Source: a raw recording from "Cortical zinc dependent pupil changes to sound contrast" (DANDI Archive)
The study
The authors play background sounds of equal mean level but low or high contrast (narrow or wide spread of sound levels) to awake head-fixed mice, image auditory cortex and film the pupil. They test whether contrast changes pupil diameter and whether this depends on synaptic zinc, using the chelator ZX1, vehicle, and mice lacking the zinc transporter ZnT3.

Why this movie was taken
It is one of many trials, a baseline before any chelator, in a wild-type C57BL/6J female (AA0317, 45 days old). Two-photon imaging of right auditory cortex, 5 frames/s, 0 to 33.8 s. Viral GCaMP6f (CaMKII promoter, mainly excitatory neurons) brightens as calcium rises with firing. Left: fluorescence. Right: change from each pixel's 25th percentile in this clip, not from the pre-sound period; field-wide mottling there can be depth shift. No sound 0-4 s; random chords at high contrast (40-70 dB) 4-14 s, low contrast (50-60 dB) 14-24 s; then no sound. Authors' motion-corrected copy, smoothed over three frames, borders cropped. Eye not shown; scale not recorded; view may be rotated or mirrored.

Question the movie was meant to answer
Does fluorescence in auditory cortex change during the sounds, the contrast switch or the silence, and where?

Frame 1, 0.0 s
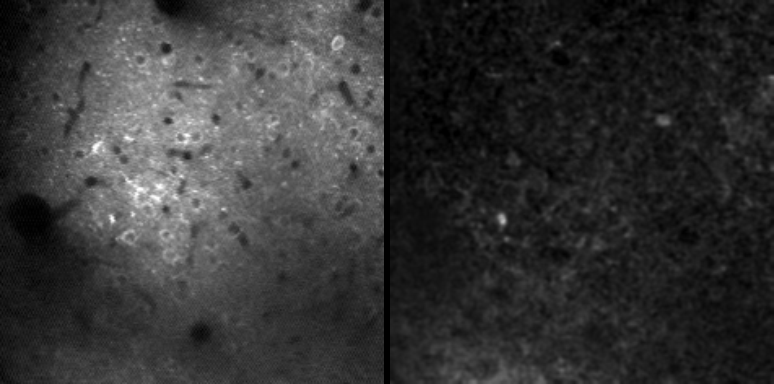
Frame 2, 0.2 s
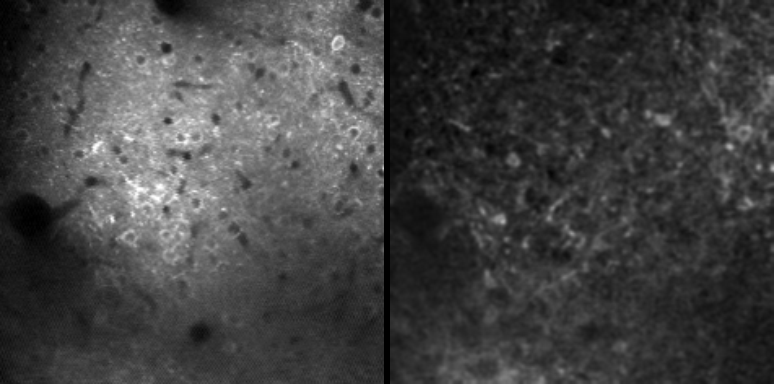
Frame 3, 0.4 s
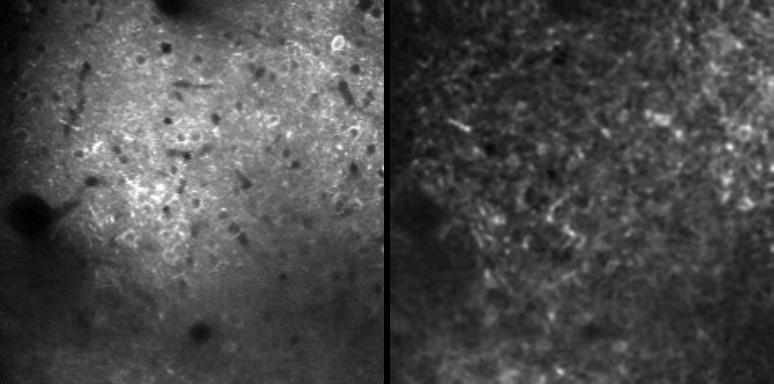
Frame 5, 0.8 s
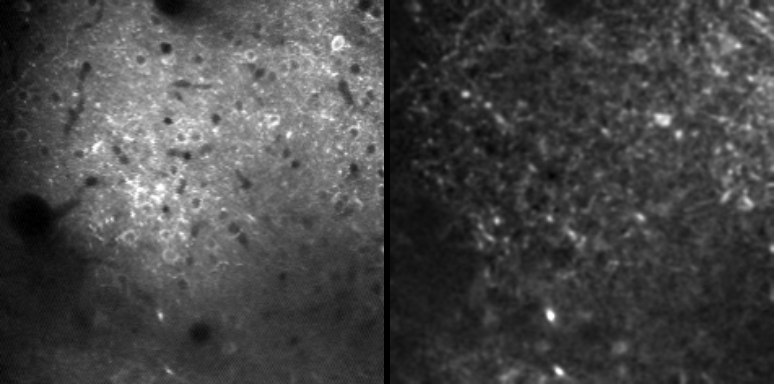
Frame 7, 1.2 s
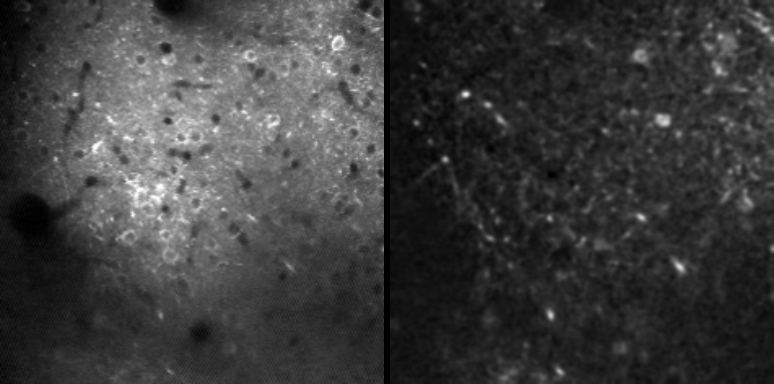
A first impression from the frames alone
A neuron active in both silences and missing during the chords. Frames show: this compact soma is raised from 0.0 s to 4.2 s, cannot be picked out at 4.8 s, and is not raised in the sampled sound frames. Around 14.4-19.2 s its site looks like a dark hole while nearby fibres lift. A faint rounded lift returns at the same site around 30.8-31.8 s and is clear at 33.8 s. The notes do not link the early and late signals. Known: some auditory cortical neurons are suppressed by sound. Inference: this could be a sound-suppressed neuron, or one tied to low arousal. Caveats: its decline began about 1 s before sound, it did not rebound at offset, and a different plane during the chords could hide it.

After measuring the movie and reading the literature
One neuron dim during sounds, chance not excluded
In one trial, a single auditory-cortex neuron glowed before the sounds, faded over the first seconds of sound, stayed dim and faintly returned some seconds after the sound ended, and this one trial cannot tell whether the sound silenced it or it simply happened not to fire.

The reader asked whether one auditory-cortex neuron is active in both silences and missing during the chords. Whether sound causes this cannot be decided: it needs repeated trials, and we have one trial of one cell.

The pixels support most of the description. At x~273, y~120 there is a ring-shaped soma with a dark nucleus. It is already raised in the first frame, peaks 74% above rest at 0.8 s, has a second bump at 2.8 s, and has decayed by about 8 s. It then stays near rest until a faint return, drifting up from about 26.6 s and clear from 30.8 s, about 10% high. Early and late signals share one footprint (r = 0.84), so they come from one cell.

Some details weaken the story. The cell stays above threshold 1.2 s into the chords, and the late signal is about a third of the early one. The "dark hole" at 14-20 s is not suppression: the soma is unchanged and the surround brightens by 4-6%. A plane change is unlikely to be the whole answer: the outline remains visible and the late rise survives regression on structure.

Chance is not excluded. Sliding the silence-sound template round the cell's own trace gives an equal or better match for 25% of offsets. Eight of 95 soma-sized spots, this cell included, are raised in both silences and low in the chords; shifted windows give 6.1 (p 0.32), and none of the five other animals shows an excess by that criterion.

Several results point the other way. Two obvious chord-phase cells reach only p = 0.065 and 0.11, so the shift test has little power. Decay is steepest at onset. Spots merely quiet during sound are in excess here (29 vs 18.9, p 0.018) and in one other mouse (p 0.029), though that set leaves this cell out. A second ring cell (x~337, y~41) shares the early bumps and steps up at 24.0 s, but it was selected after the fact and tracks the structure component.

Low arousal is not supported: the pupil is widest when the cell returns. A start-of-trial movement or arousal response remains possible, since the peak coincides with a field-wide flare and AA0334 has a larger early brightening that collapses near 4 s; no movement record is provided.

PMC2214813 already shows tone-suppressed background firing. The source paper could not be opened. My judgement: a real time course, cause untested; chance sparse firing about 45%, sound suppression about 25%, start-of-trial state about 18%, depth about 9%.

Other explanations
1. True suppression by the chords, about 25%. For: steepest fall at 4.0-4.4 s in this and the second cell; quiet for most of 8-24 s in plane; excess of sound-quiet spots (p 0.018, uncorrected for 18 tests). Against: lit until 5.2 s, no dip below resting level, no sharp return at offset, one trial; the fall also fits indicator decay.
2. Start-of-trial movement, arousal or scanner-onset response, about 18%. For: peak coincides with the field-wide flare at 0.4-0.8 s; the second cell shares the time course of the early bumps; AA0334 shows field brightening of 17-23% through 0-4 s that collapses at about 4.2 s, with a concurrent change in image structure. Against: in the other four movies the field maximum at 0-2 s is only 3-11%, and the soma outlasts the flare. Untested: no movement record.
3. Depth shift, about 9% as the whole cause. For: soma minus annulus correlates with -PC1 (0.59 after 4 s), and early and late silence images resemble each other (0.96) more than early silence resembles chord frames (0.88-0.94); the steep fall overlaps the start of the PC1 step. Against: the outline stays visible; the soma had fallen from 0.74 to 0.18 by 4.4 s, when the step was beginning; the late rise survives regression. The components may mix depth with fibre activity.
4. Low arousal, about 2%. Against: the late return comes with the largest pupil values (124-128%). r with pupil is -0.37 overall, as this idea would predict, but +0.26 without the first 4 s (17 bins).
5. Display artefact, <1%: the pattern is present in the left fluorescence panel and does not depend on the percentile baseline.

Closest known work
Nearest: PMC2214813 (opened at passages): unanesthetized rat auditory cortex, cell-attached; tones raise or lower firing, with an example neuron whose background activity is suppressed. Same: single auditory-cortex neurons quieter during sound. Differs: rat, spikes, 100 ms tones, many trials; here one trial of 20 s chords with calcium. What is left as new: nothing established; at most a candidate for suppression lasting 20 s at both contrasts.
PMC13326863 (opened at passages): mouse auditory cortex imaging; subsets of neurons are excited or suppressed with spontaneous and sound-triggered whisking. Relevant to the movement rival; differs in that no whisker data are available here.
PMC10499203 (opened at passages): individual auditory cortex neurons vary with locomotion speed, mostly positively; no sound-silence contrast of this kind in the passages read.
PMC7318612 (opened at passages): axial shifts of a few microns give false changes, chiefly in boutons; large structures vary little. Same concern, different structure.
PMC10514716 (opened at passages) and PMC5876454 (opened at passages): zinc and sound-evoked responses in mouse auditory cortex; no silence-only cell in the passages read.

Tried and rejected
Cell out of plane during chords: rejected, outline seen in raw frames 40, 60, 90. Early and late signals from different cells: rejected, footprint r = 0.84. Active dimming below baseline at 14-20 s: rejected, the surround rises instead. Depth shift producing the late rise: disfavoured by regression, though no independent depth channel exists. Low arousal: not supported. Positive control for extraction: the same trace method finds two chord-phase somata (x 170, y 57 and x 267, y 27) with dF/F of 0.6-1.0. Positive control for the shift test: those two reach only p = 0.065 and 0.11, so a non-significant result from that test is not evidence of absence.

